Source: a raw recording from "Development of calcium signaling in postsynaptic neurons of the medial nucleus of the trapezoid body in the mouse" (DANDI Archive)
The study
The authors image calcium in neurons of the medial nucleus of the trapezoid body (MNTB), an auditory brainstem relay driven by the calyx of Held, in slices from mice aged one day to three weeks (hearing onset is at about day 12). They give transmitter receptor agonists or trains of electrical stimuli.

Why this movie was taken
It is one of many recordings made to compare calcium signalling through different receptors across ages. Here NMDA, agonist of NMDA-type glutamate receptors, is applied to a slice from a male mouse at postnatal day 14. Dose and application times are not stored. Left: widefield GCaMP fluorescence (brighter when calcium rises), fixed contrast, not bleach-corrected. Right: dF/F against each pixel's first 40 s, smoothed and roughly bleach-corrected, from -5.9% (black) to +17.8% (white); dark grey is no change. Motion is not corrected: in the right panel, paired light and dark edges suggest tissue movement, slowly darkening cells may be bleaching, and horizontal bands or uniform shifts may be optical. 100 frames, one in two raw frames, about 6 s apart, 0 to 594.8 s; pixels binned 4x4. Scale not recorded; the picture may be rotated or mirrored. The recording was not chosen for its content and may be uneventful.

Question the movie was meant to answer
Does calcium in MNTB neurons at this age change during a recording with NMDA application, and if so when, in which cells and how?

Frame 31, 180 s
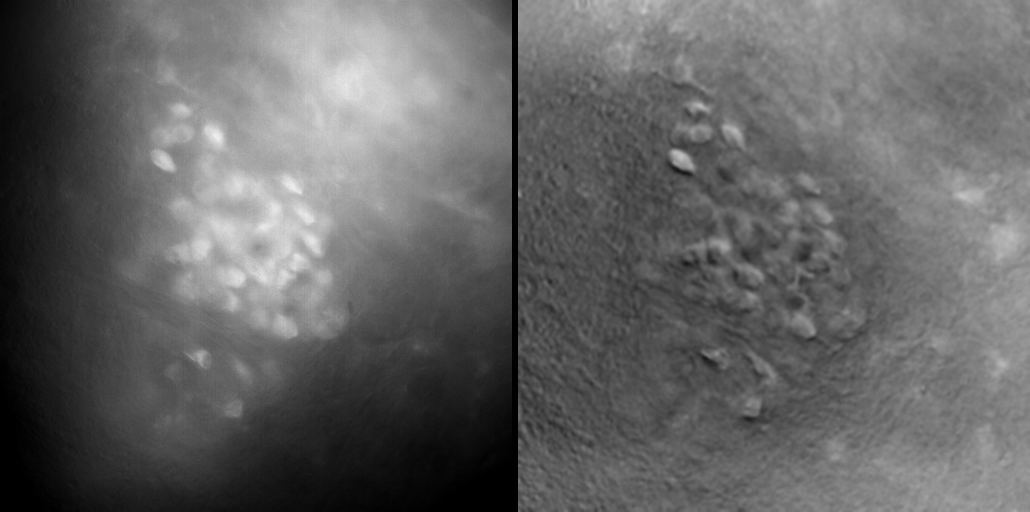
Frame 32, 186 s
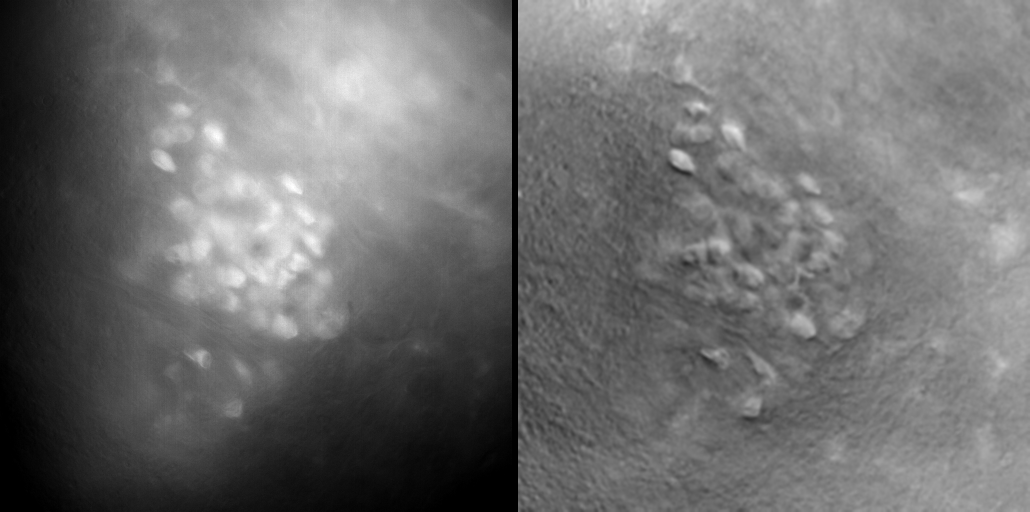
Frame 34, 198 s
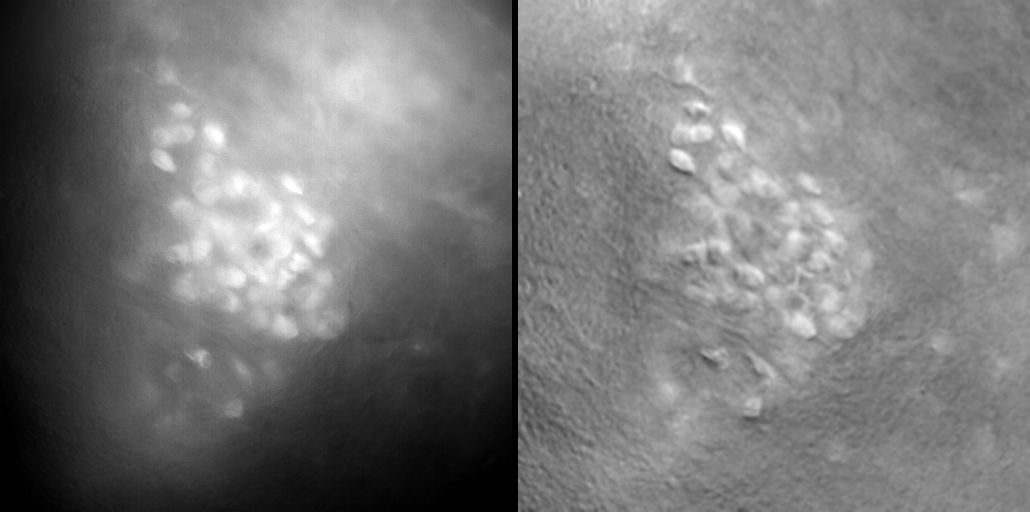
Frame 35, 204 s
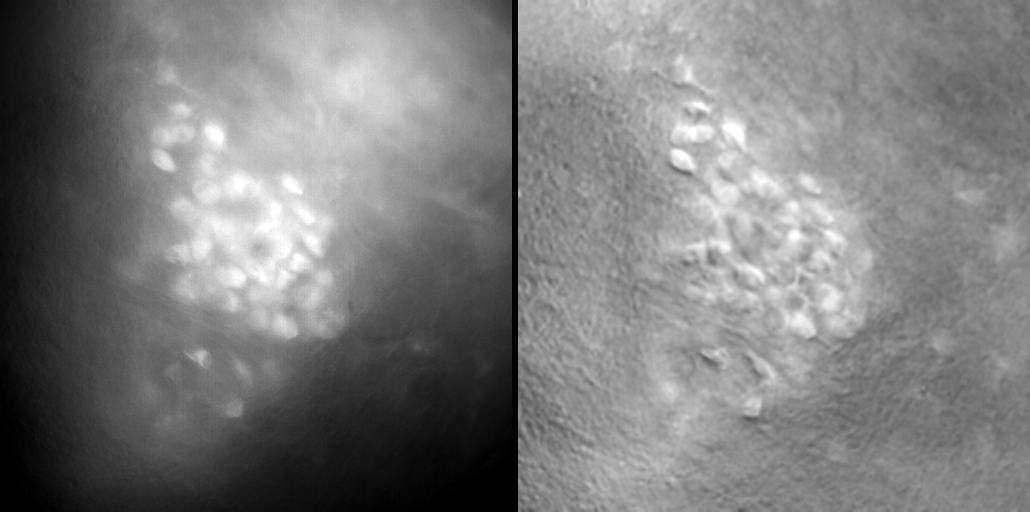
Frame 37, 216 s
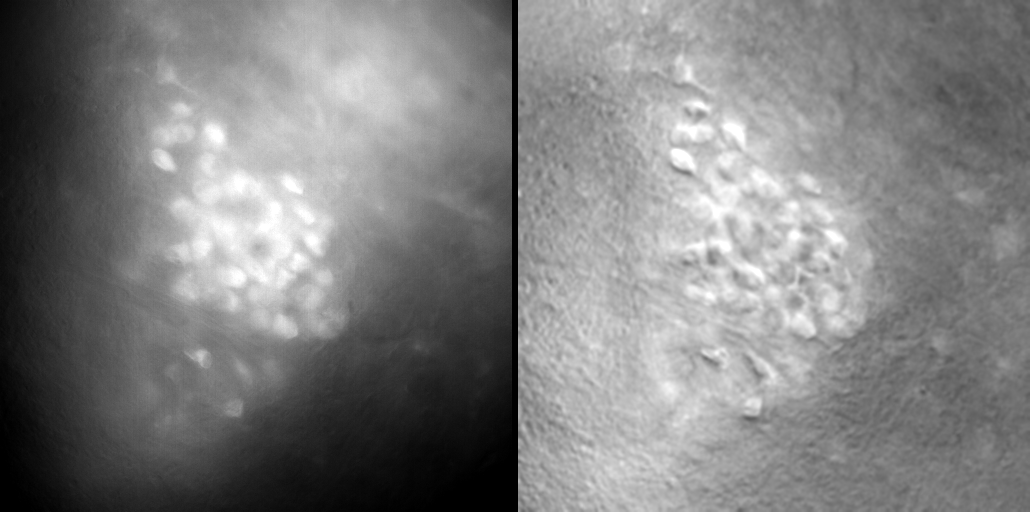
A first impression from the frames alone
The calcium response crosses the slice as a front with a falling back edge. Seen: tissue on one side lightens at 168-180 s and fades from about 186 s. The cluster fills at 186-204 s and peaks at 210-216 s. Tissue on the far side is still rising when the first side is already falling. Rise and fall on opposite sides of the field rule out a uniform optical shift. Inference: an arriving drug front is the simplest cause, but early fading behind the front is not what a steady bath concentration would give unless NMDA receptors desensitise or the application was brief. A self-propagating depolarisation, carried by released glutamate or potassium, would also rise, peak and decay in positional order. It would change the meaning of the recording, because somatic calcium would then partly report network depolarisation and not each neuron's own NMDA receptors.

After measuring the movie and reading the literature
NMDA calcium response sweeps slowly across the slice
After NMDA was given to this auditory brainstem slice, the calcium signal rose first on one side, moved through the cell cluster to the far side over about 25 seconds and faded first where it began; uneven arrival and loss of the drug in the tissue is the simplest cause but was not tested.

The tests that would settle the cause were not possible: no dye, reversed flow, depth record, receptor block or wash time exists. The one indirect test of depth failed in the main movie. What follows is a firm observation in one movie and an unproved explanation.

Calcium signal rises first in tissue on the right, then through the MNTB cluster, then on the left. Half-rise is at 174 s on the far right, 188 s and 195 s at the near and far edges of the cluster, and 198 s on the left. The right is already falling while the left is climbing, so an illumination step or horizontal band cannot explain it. Among 51 cell-sized spots in the cluster the order holds (R2 0.77), and tissue shifts under a pixel during the rise. With glare removed, the direction persists but explains little (R2 0.15). The movie keeps every second frame, bins 4x4 pixels and sums light over depth. Subsampling and binning cannot make opposite signs on two sides, and the raw-intensity panel shows the same order without bleaching correction. Depth summing could turn a difference in depth into an apparent sideways front.

The response changes shape as it crosses. The 10-90% rise doubles from 15 to 30 s and the share of peak left after 72 s climbs from 16% to 74%. Places that gain signal first lose it first, as drug entering and leaving over unequal distances would give; a self-regenerating wave should keep its shape. Late focus loss affects the slow decay. Against diffusion, peak size does not fall with distance. Larger responses are also later (r 0.51), so cell kinetics contribute.

A gradient appears in 3 of 4 other NMDA movies, weaker (R2 0.32-0.41) and in different directions; only 1 of 4 passes with glare removed. The same-animal NMDA slice lacks one in its half-rise. Sharper cells respond earlier in 3 of 5 NMDA movies, not in the main one. AMPA rises nearly at once in another slice, a weak control.

Drugs were bath-applied to a 0.5 mL chamber at 2-3 mL/min. Bulk flow should cross the field in about a second (inference), so a delay inside tissue is needed. A spreading depolarisation remains possible: about 0.6 mm/min if sensor pixels are 6.5 um, below published 1.7-9.2 mm/min, but thin or brainstem slices run slower.

The source paper averages 8-12 cells per slice and, where read, gives no onset order. Averaging cells whose timing differs by up to 20 s should blunt the mean trace, though this was not measured. The value is a caution about delivery.

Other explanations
1. Tissue and cell kinetics (about 20%, and a likely contributor). For: flanks lead the MNTB in several movies; the largest lag step is at the cluster edge; later cells have larger responses in the main movie and rec_16244258 (r +0.51, +0.59). Against: order continues within the cluster (R2 0.77), left tissue is as late as the far cluster edge, and 10% times are ordered too.
2. Self-propagating depolarisation by potassium or glutamate (about 10%). For: slow ordered travel, peak not attenuated. Against: rise broadens, onset is gradual, the same-animal slice lacks a half-rise gradient. Speed: 15 px/s is about 0.6 mm/min if sensor pixels are 6.5 um (assumed), below the 1.7-9.2 mm/min quoted in PMC9410770; but that model gives 1.2 mm/min in 200 um slices and predicts slower brainstem fronts, and PMC4011844 measured slower brainstem fronts. Speed is not decisive.
3. Optical: bands, glare, focus (about 3%). Bands follow rows and cannot make left-right order; glare blurs timing but cannot make opposite signs.
4. Desensitisation or calcium-dependent inactivation for the fading: not separable from a brief application because wash time is not stored; it would not give position order alone.

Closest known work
Nearest opened: PMC13679670, the source. Same preparation and NMDA responses; it gives averages per slice and, in the passages read, no spatial timing. Left as new: only the ordered onset and loss across the field in this movie.
PMC4045546 (opened in passages): drug entry into 400 um slices is slow and depends on depth. Same principle; other drugs, electrodes, half-times of tens of minutes in mid-slice.
PMC9410770 (opened in passages): model of spreading depolarisation in slices, 1.2-4.8 mm/min by condition, predicted slower in brainstem. Potassium-triggered.
PMC4011844 (opened in passages): ischaemic depolarisation fronts in brainstem slices, slower than in forebrain. Light transmittance, no NMDA or MNTB.
PMC3384623, PMC8663723 (seen in search only): NMDA calcium responses and spreading depolarisation in other tissue.

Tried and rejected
- Band correction by one fixed row profile left drifts at top and bottom rows, so edge rows were not used for plane fits.
- Centripetal invasion: after the plane is removed, distance from the cell centroid correlates with time at r -0.29 (main), -0.21, -0.45, -0.29, -0.07 in the others. A weak late-core tendency remains and is not excluded.
- A plane is a poor summary outside the main movie: cell-time SD falls only 14.6 to 11.5, 10.3 to 7.9, 14.0 to 11.7 and 10.8 to 10.6 s (main: 6.3 to 3.1). In rec_16244267 the peak-time direction (0.6, 12.7) differs from the half-rise direction (4.4, 3.1).
- Local cell contrast was too noisy in most movies to map fronts.
- AMPA as a test of bath arrival: the brief rise may be one source spread by glare, so it is a weak control.
- Literature searches found no report of an NMDA response front in MNTB.

